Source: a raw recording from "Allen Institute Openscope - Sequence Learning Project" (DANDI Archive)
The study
Head-fixed mice on a running wheel passively watch three 2 s greyscale natural movie clips (A, B, C) while two-photon microscopy images four visual cortical areas at two depths each. Random-order sessions come before and after training sessions, in which A-B-C is repeated for 50 min. The project asks whether cortical neurons come to predict a learned sequence, and whether this is common to several areas.

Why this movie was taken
It is one of many recordings, not chosen for its content, so it may be uneventful. It is an excerpt 34 min into a training session (A-B-C repeats 343-353 of 500; one earlier training session on record). Awake male mouse 703100, 136 days old, Cux2-CreERT2;Camk2a-tTA;Ai93; primary visual cortex, 182 µm deep. GCaMP6f in upper-layer excitatory neurons brightens when a cell fires. Left: fluorescence. Right: same field as dF/F against each pixel's median in this clip, black 0% to white +54%; flickering speckle is noise. 161 frames over 59.58 s (about 0.37 s apart), each averaging 4 raw frames; motion-corrected, smoothed; 1.19 µm per pixel. A starts at -1.2 s, B at 0.8, C at 2.8, A at 4.8, and so on every 2 s without gaps. Mean running speed is 13-25 cm/s.

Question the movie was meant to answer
Which cells, if any, change brightness, when, and does this relate to the clips or their order?

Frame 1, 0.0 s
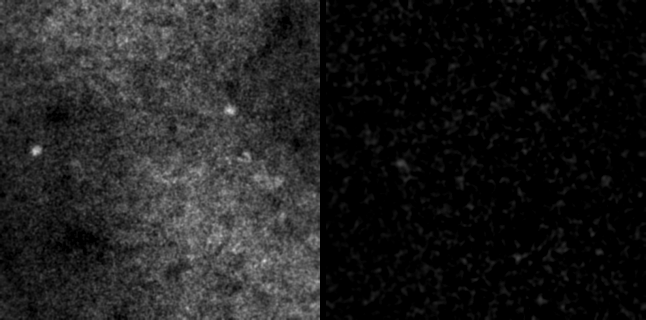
These are layer 2/3 excitatory neurons of primary visual cortex, packed into a felt of their own dendrites and axons. They receive image-driven input, largely relayed from thalamus through layer 4, along with recurrent, feedback and running-related input. When a cell spikes, calcium enters through voltage-gated channels and binds GCaMP6f, which brightens quickly and fades over some hundreds of milliseconds, so each transient is a smeared report of spiking. In other recordings, upper-layer firing is sparse, with few cells answering any one scene. After hundreds of A-B-C repeats, a cell could follow a clip's content, anticipate the next clip, have adapted, or follow running instead; with the order fixed, content and position in the sequence cannot be separated here.

Now, 1.2 s into clip A, the population is nearly quiet. Diffuse baseline fluorescence probably comes mostly from neuropil, and the dark patches are probably vessels or their shadows. Two compact, soma-sized bright bodies show no matching rise in dF/F, so they are near their usual level, perhaps through strong expression or calcium overload rather than current firing. The one candidate responder is a faint soma-sized patch beside the left-hand bright body, slightly above its median; it could be a weak or decaying transient, and one frame cannot link it to A.

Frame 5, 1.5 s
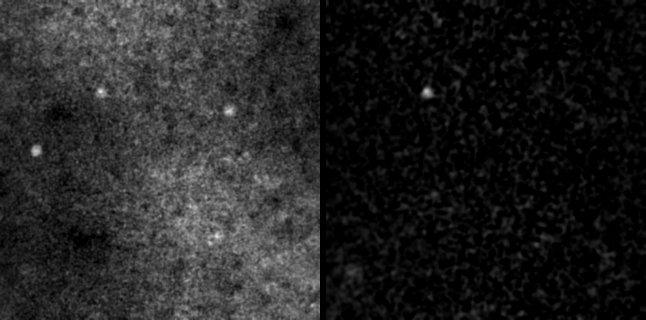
One layer 2/3 neuron has now fired, probably in a short burst, while its neighbours stay near baseline. Its soma, lying between the two persistently bright bodies, was indistinguishable from neuropil at 1.1 s and is the strongest dF/F signal at 1.5 s. Calcium therefore rose within about one frame, as expected when spikes open voltage-gated channels and GCaMP6f binds the influx.

The rise falls roughly 0.3-0.7 s into clip B. V1 usually answers an image within about 0.1 s, so a feature partway through B is a likelier trigger than the A-to-B switch, but spontaneous or running-related firing fits equally well until the cell repeats at this phase. Brain movement in depth is a less likely cause, since both bright bodies hold steady.

The earlier candidate beside the left-hand body had faded by 0.4 s, so it was at most a weak, ending transient.

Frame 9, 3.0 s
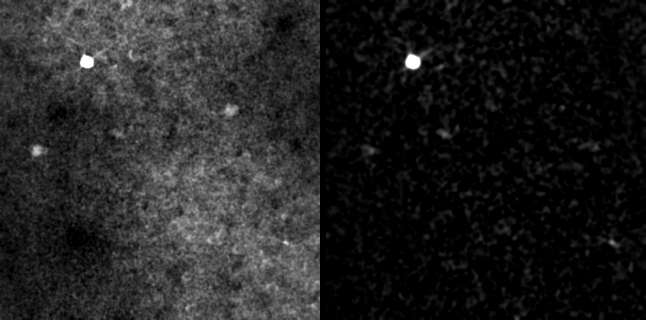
Layer 2/3 neurons are firing one after another in brief, separate episodes, so activity remains sparse. The first responder faded by 1.9 s, when another neuron lower in the field lit up; that cell was almost dark by 2.2 s, a decay that fits a few spikes and GCaMP6f's fast kinetics. By 2.6 s three more had risen: one lower, one at the field edge, and one above the first responder. The last became by far the strongest at 3.0 s, with its neighbours little changed.

Its soma began as a ring, because GCaMP6f mostly stays out of the nucleus, then saturated the display, and thin processes beside it brightened. They are probably its dendrites, where back-propagating spikes can open calcium channels, so it likely fired a strong burst.

Its weak start falls around the B-to-C switch. Frame averaging cannot separate late-B drive or anticipation of C from a response to C's onset, and spontaneous firing is also possible. Repeats must decide.

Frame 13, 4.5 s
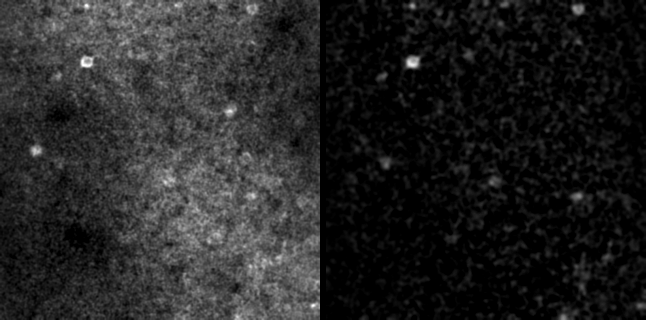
Successive small groups of layer 2/3 neurons are firing through clip C, and the strongest cell has fired twice. Its calcium fell from display saturation at 3.0 s to near baseline by 4.1 s as influx stopped and calcium was cleared, then its soma returned as a bright cytoplasmic ring at 4.5 s. That rebound needs new spikes. It comes before A can drive V1, so this cell is not simply marking the B-to-C switch; two features of C, anticipation of A, or spontaneous or running-related bursts all remain possible.

Between these bursts, about 0.9 s into C, two separate somata and one at the upper field edge rose together at 3.7 s. One had gone by 4.1 s, the second faded more slowly, and the edge cell stayed raised to 4.5 s, probably through longer firing. Another neuron, lower in the field, peaked at 4.1 s and had largely decayed one frame later. Shared image drive could align the trio, but most neighbours stayed quiet, which argues against a global running or arousal surge.

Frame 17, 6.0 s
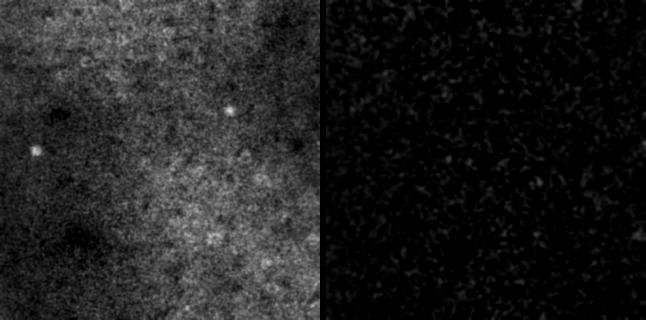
A different set of layer 2/3 neurons fires early in clip A, then activity falls back almost to silence. The strongest C-period cell lost nearly all its second transient by 4.8 s, so its rebound was brief. At 5.2 s, about 0.4 s into A, two other somata were bright, one above it and one deeper in the field, along with a signal at the upper edge. The upper soma shows an angular, pyramidal outline with a thin process, probably a calcium-filled dendrite.

Neither soma stood out at 4.8 s, so a response to A's early images fits better than anticipation during C, though spontaneous firing remains possible. At 5.6 s the upper soma was back near baseline and the deeper one had lost about half its signal, as GCaMP6f does after brief firing.

The current moment, 1.2 s into A, repeats the phase of 0.0 s, and the population is again nearly quiet. That agrees with this part of A driving few cells here, but two passes are weak evidence.

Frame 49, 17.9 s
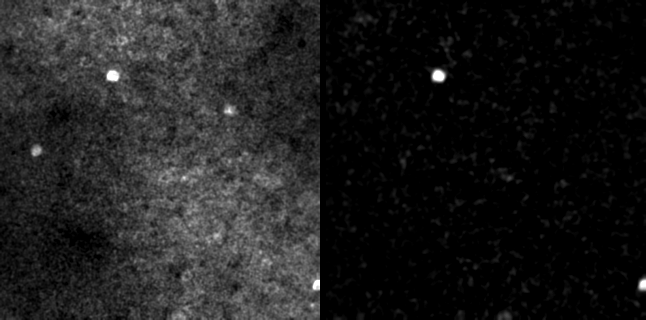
The same layer 2/3 neurons now fire again at the same points of the clips, over two full passes, so much of this sparse activity is locked to the stimulus. In B, a small corner neuron brightens within 0.6 s of onset (7.1-7.4, 13.0-13.4 s), and the lower neuron first seen at 1.9 s returns weakly about 1 s in (7.8, 13.8 s). An upper-edge neuron then fires strongly, starting before C (8.6, 14.5 s). The strongest early C cell repeats its double response, near C onset and about 1.5 s later (8.9 and 10.4 s; 14.9 and 16.4 s), but with far less calcium than at 3.0 s. Another upper neuron peaks around the C-to-A switch (10.8, 16.8 s).

Early in A, two neighbouring upper neurons fire together (11.2, 17.1 s); the angular one was also active at 5.2 s. At 17.1 s both are saturated, with bright processes radiating from them, probably calcium-filled dendrites. The angular cell has since faded, while its partner stays saturated: longer firing, or a large somatic load clearing slowly.

Activity fell to near silence late in A at 12.3-12.7 s. Timing thus repeats better than response size, which running, arousal or local network state might scale.

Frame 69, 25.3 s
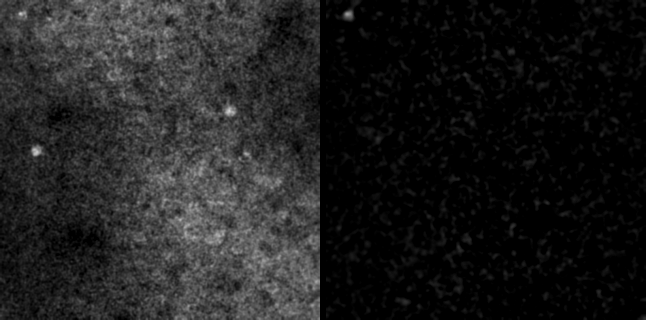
Layer 2/3 runs through the same series again: B cells, a swell through C, early-A cells, then near silence. The saturated partner cell had faded to a trace by 19.0 s, just after B began, so its calcium cleared normally. The corner neuron fired early in B at 19.0-19.4 s and the lower mid-B neuron at 19.7 s. The upper-edge neuron fired late in B and was still raised 0.7 s into C. The double-peaked C cell answered at its usual times, 20.9 and 22.3 s, but only weakly. At 22.7 s a nucleus-sparing soma saturated; it was also active at 10.8 and 16.8 s, always as C ended. The angular cell and its partner fired early in A again (23.1-23.5 s).

Fluorescence between somata was also raised in C, probably pooled calcium in axons and dendrites. Since it follows the clips on each pass so far, image drive is likelier than chance changes in running or arousal, and the steady bright bodies argue against a depth shift.

That signal was gone by 24.2 s. Now, 0.4 s into B, the corner neuron is raised for the fourth B pass in a row, which makes chance an unlikely explanation for it.

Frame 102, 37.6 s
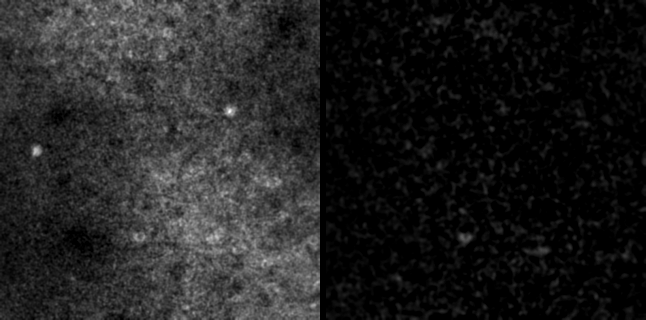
Layer 2/3 now shows how much a neuron with fixed timing can change in strength. The mid-B neuron peaked at 26.1 s, saturated as a nucleus-sparing ring from 31.7 to 32.0 s, and glows weakly now, 0.7 s into the next B. Counting 1.9, 7.8, 13.8 and 19.7 s, it has been active about 1 s into every B pass so far, so drive by that part of B is far likelier than chance; a learned position in the sequence would look the same.

The double-peaked C cell was barely raised at 27.2 s, then saturated from 32.8 to 33.5 s and rebounded at 34.3 s. The upper-edge neuron saturated around both C onsets. At 27.9 s a different, usually quiet neuron saturated, and near 28.7 s an upper-edge cell lit with thin processes, probably dendrites. The neuron that fires around the C-to-A switch was weak at 28.7 s and saturated at 34.6-35.0 s.

Early in A the partner cell fired on both passes, while its angular neighbour had become faint. Gain therefore shifts separately in different cells, which a single arousal or running signal would not explain easily. Activity collapsed by 30.5 and again by 36.1 s, so late-A quiet recurs.

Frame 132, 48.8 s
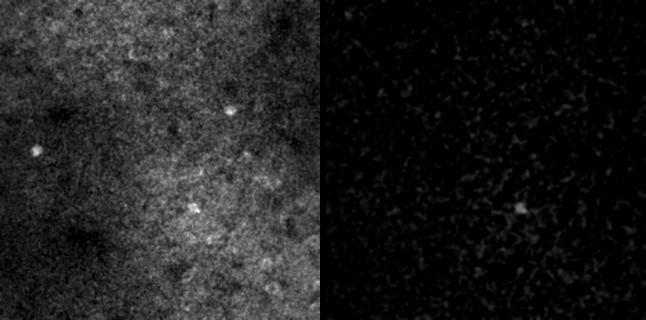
Layer 2/3 keeps its order of firing over two more passes. The mid-B neuron went on to saturate at 38.0 s; at 42.8 s it was at baseline, at 43.6 s a nucleus-sparing ring, and at 43.9 s saturated, before fading at 44.3 s. It has now answered eight B passes in a row. The first responder of 1.5 s also reappeared at 43.9 s, again in mid-B, after missing or nearly missing most passes between.

The C cell saturated with bright processes at 38.7-39.5 s, where its second response was only a shoulder on the decay, and was weak at 45.1 and 46.5 s. The upper-edge neuron fired around both C onsets. Many separate cells were active late in C at 46.5 s, and the neuron of the C-to-A switch fired at 40.6-41.0 s and faintly at 46.5 s. The two early-A neighbours were clear at 41.3 s and faint at 47.3 s. Silence followed late in A both times, at 42.1 and 48.0 s.

Now, at B's onset, one soma is raised that also fired early in A at 5.2 and 47.3 s. It was not active at B's onset on other passes, so late-A input or spontaneous firing is likelier than B drive.

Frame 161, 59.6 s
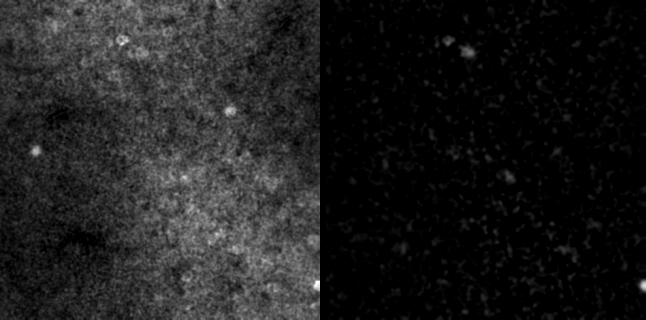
Layer 2/3 closes with two more passes of the same ordered ensemble. The corner neuron fired early in B (49.2-49.5, 55.1 s), and the mid-B neuron saturated at 49.9 and 55.5-55.9 s, completing activity on all ten B passes. The upper-edge neuron was weaker than usual around both C onsets, while the double-peaked C cell saturated at 51.0 and 57.0 s and rose again at 52.5 and 58.5 s.

The neuron of the C-to-A switch saturated at 52.9 and 58.8 s. It starts too early for A's images, which leaves late-C drive or anticipation of A. Its angular neighbour fired just after, about 0.3 s into A (53.2, 59.2 s), with a central patch, so early-A drive fits these two. Their glow at 53.6 s and now is decaying calcium. The partner cell, strong early in A from 11 to 41 s, has almost dropped out.

Not every cell follows the clips. The lower right-edge neuron stayed bright from 57.0 to 58.8 s, dimmed and rebounded now, probably with new spikes; it fired at other phases at 17.9 and 33.9 s. A single bright ring near 54.4 s shows late A is not always empty. The fixed order leaves content and prediction inseparable.

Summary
Upper-layer excitatory neurons of visual cortex combine image-driven input with recurrent, feedback and running-related input. Their spikes admit calcium, which GCaMP6f reports; in this mouse line isolated single spikes are often missed (PMC8060029), so quiet means no bursts. Firing here was sparse and passed through the same neurons in the same order over about ten A-B-C passes. A corner neuron fired early in B (nine of ten passes), a lower neuron about 1 s into B (all ten), and an upper-edge neuron from late B across C's onset (all ten). The double-peaked C neuron followed, then an upper neuron around the C-to-A switch (all ten) and its angular neighbour 0.3 s into A. By late A the population had almost fallen silent on every pass, though a few cells could stay bright, as at 17.9 s. At least 18 of 138 active sites kept their phase; none of 138 control positions did so as strongly. Diffuse signal, probably neuropil, followed the same cycle.

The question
Partly answered. Many cells clearly follow the clips, with timing too regular for spontaneous firing, while some, such as the lower right-edge neuron, do not. Whether order matters is not answered, because the sequence never varies. The upper-edge neuron starts 0.2-0.4 s before C and the C-to-A neuron a similar time before A, so each could follow the end of one clip or anticipate the next. The C neuron's onset is too close to the switch for 0.37 s frames to place. In a random-order session from this mouse three days earlier, where cells could not be matched, the population signal also rose early in A, after A or grey as well, and fell later in A. That swing therefore needs no learned order. In a training session three days later, the corner site again brightened on all ten B passes, so its timing probably lasts for days.

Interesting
1. The C neuron fires near C onset on all ten passes, and on most again 1.2-1.5 s later. Two moments of C may contain a feature it prefers, or the second may anticipate A. The pairing is fairly certain, its cause unknown. Map its receptive field, and present C in random order or cut short.

2. Timing is steadier than size, and cells change size separately. The C neuron was weak on passes two to five and eight; the partner cell was strong early in A on six passes (11-41 s), then nearly absent. A single running or arousal gain cannot easily explain both, and coarse running speed did not track the number of active sites. Across weeks, V1 responses to movies also keep their timing while gain varies (PMC8397750). Regress each cell's peaks on running and pupil size across the session.

3. Two compact bodies stay bright without transients and lack the dark nucleus of responding cells. They may be neurons with indicator in the nucleus, a sign of damage in culture (PMC5904127), or high-expressing silent cells. I am confident they are unresponsive here, not why. Check them in z-stacks, across days, and with nuclear staining afterwards.

